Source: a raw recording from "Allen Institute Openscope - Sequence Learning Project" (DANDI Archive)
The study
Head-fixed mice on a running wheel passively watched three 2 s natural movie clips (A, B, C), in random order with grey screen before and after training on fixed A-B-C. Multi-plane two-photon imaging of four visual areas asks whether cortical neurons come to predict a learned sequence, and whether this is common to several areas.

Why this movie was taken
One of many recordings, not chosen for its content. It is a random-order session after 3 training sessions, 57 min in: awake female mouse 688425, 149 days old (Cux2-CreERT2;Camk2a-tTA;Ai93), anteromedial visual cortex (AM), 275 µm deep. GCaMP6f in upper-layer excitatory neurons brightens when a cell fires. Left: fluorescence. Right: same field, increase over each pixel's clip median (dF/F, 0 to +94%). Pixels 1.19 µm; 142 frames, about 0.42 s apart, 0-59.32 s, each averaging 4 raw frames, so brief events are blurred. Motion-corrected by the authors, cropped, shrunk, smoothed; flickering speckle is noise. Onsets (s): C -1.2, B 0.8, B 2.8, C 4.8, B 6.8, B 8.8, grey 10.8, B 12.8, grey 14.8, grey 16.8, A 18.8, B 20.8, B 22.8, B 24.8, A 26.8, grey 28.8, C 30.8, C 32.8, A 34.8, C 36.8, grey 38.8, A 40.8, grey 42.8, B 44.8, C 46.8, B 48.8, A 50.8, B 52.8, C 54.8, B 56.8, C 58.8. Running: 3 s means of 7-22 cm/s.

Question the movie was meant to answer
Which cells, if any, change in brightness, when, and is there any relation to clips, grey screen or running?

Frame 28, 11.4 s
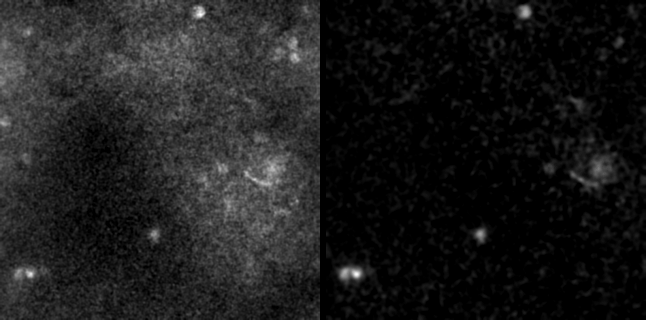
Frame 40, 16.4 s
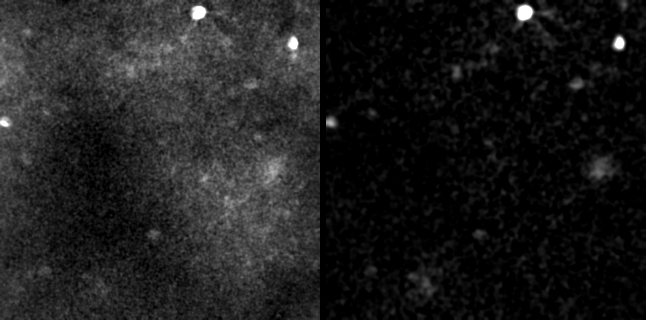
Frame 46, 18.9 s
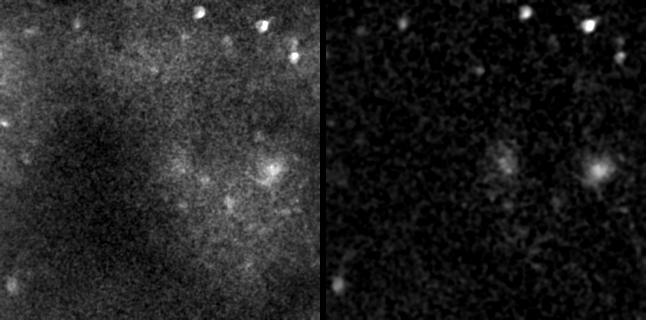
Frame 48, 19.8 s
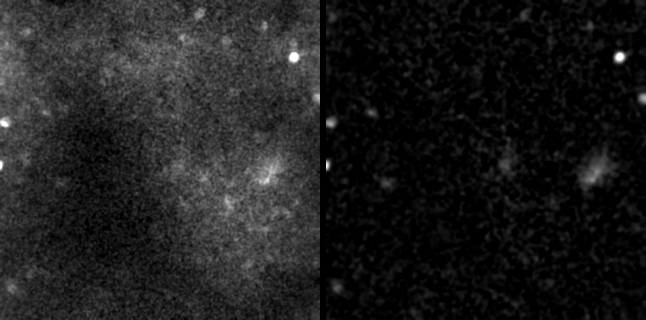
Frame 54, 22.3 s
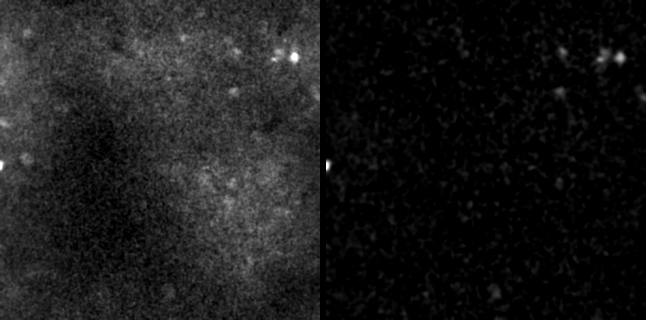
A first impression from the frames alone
A small group of neurons fires when the movie is replaced by grey. Seen: the upper soma starts within about 0.7 s of all five grey-period onsets (weakly at 39.5 s) and does not start in a clip. The soma beyond the dim zone lights in all five at less regular delays. Inference: this could be clip offset, release from suppression by the clips, or absence of an expected clip. It is unexpected for a visual area only in that grey draws more activity than natural movies. One minute cannot separate the causes. The soma beyond the dim zone sits in a tight cluster, so its identity across periods needs checking.

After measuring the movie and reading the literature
Some visual neurons fire only on grey screen
In one mouse, two nerve cells in one visual area and three in another lit up almost only when short film clips gave way to a blank grey screen, much like the "stimulus-off" cells already described.

Untested first: what the cells respond to. No contrast series, luminance, pupil record or pre-training movie was available, so the mechanism and any role of learning are inference.

Seen: two of 95 ROIs in this AM movie are confined to grey. The upper soma passes a strict two-frame test in 5 of 6 grey presentations and 0 of 18 clips, and stays bright for all four seconds of a double grey. The soma in the lower-left cluster is one cell in 8 measured frames, active in all five grey periods, though up to 2 s late (4 of 6 greys and 0 of 18 clips on the strict test). The objects near the curved process prefer grey but also fire in clips. A third significant ROI follows the curved process and is not counted.

Three of 53 ROIs in PM of the same mouse and day do the same: 4 of 9 greys each and 0 of 12 clips on the strict test, 6-7 of 9 on the looser one. Three movies of other mice show none, but hardly any clip-selective cells either. The same AM field in an earlier movie without grey shows both cells silent; 26 of 44 comparable ROIs were silent too, so this is weak support.

Could processing have made it? The right panel is scaled to each pixel's median, but the traces come from the left panel and the cells are visible there. Averaging four raw frames blurs latency to about 0.4 s and hides brief clip spikes; it cannot time brightening to grey. Saturation clips the upper soma's largest response. A one-minute excerpt limits the sample to six greys here and nine in PM. Shift is under 0.7 px.

Against the first reader: grey does not clearly draw more total activity. Onset share is at expectation in AM (0.212 against 0.207) and below it in PM (0.218 against 0.310), while mean dF/F is mildly higher in AM only. Cells preferring clips are as common or commoner.

Release from suppression by the clips fits best, at about 70%; a brief offset response fits PM (14,168) better. Running does not differ between grey and clips, and its correlation with grey amplitude changes sign between cells. Responses also vary several-fold between greys, unexplained.

The nearest paper opened, PMC12094227, describes step-like stimulus-off neurons enriched in higher visual areas; PMC7591255 describes low-contrast-preferring layer 2/3 pyramidal cells, and PMC10849505 grey-responsive cells in a sequence study. No source paper was found. Only the setting is new. The finding is real but expected.

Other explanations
1. Transient clip-offset (OFF/rebound) response, about 18% as the main account, probably true of some cells. For: rises about 0.5-0.8 s after onset; PM (14,168) decays within grey. Against: the upper soma's 4 s.
2. Luminance or pupil change at grey, about 7%. Not testable: no pupil or screen luminance given.
3. Omission or prediction error after A-B-C training, about 3%. Not testable without pre-training movies. Against: cells fire after any clip in random order; grey after B is not reliably stronger (Mann-Whitney p 0.07-1.0 over five cells).
4. Running, about 1% as trigger: mean speed was the same in grey and clips (16.0 and 16.4 cm/s AM; 10.9 and 11.4 PM). As a gain it is unresolved and inconsistent: grey amplitude against speed has r=-0.90 (upper), +0.78 (lower left), -0.83, -0.10 and +0.33 (PM); n=6 or 9, with speed only in 3 s means. This speaks against a simple "only while running" gate.
5. Chance, about 1%: familywise correction and circular shifts (0/127 for each of the five).
6. Motion, bleaching, neighbour bleed-through: excluded for the two AM cells.

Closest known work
Nearest: PMC12094227 (opened). Electrophysiology in mice seeing flashed images; STIM-OFF clusters 4 and 5 are suppressed during images and raised in gaps and omissions, cluster 4 step-like; not image-specific, larger fractions in higher-order areas than in V1, modulated by running. Same: release when the stimulus goes, any preceding stimulus, higher areas. Differs: spikes, brief images, a task. Its Fig. 4 caption (cluster PSTHs) suggests a plot of this class; figure not seen.
PMC7591255 (opened): Allen two-photon in V1; fraction suppressed by contrast relative to blank grey, and a large low-contrast-preferring layer 2/3 Cux2 group enhanced by running. Differs: V1, gratings.
PMC10849505 (opened): sequence training in V1 layer 2/3; counts grey-responsive cells, about unchanged by training, and only one exclusively omission-firing cell of 107. Differs: V1, gratings, fixed sequences.
PMC5946730 (abstract only): locomotion and cell types in darkness and with stimuli.
What is left as new: only the setting, i.e. natural clips in AM and PM seen by two-photon imaging.

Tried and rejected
Bleed-through among the clustered lower-left somata: rejected by centroids except frame 28. Greater total activity in grey: not supported. By onset share AM is 0.212 against 0.207 expected and PM 0.218 against 0.310. Mean dF/F points mildly the other way in AM (0.047 grey against 0.028-0.039 clips), but grey is below B and C in PM and lowest of all stimuli in LM and V1. Stronger grey after B: not significant. Running-only gate, raised in my first draft: weakened by a check. (250,101) and (219,80) dropped as independent grey cells after viewing their traces. A plotting error cut a check short; its PM traces were completed and registration was redone in a check.

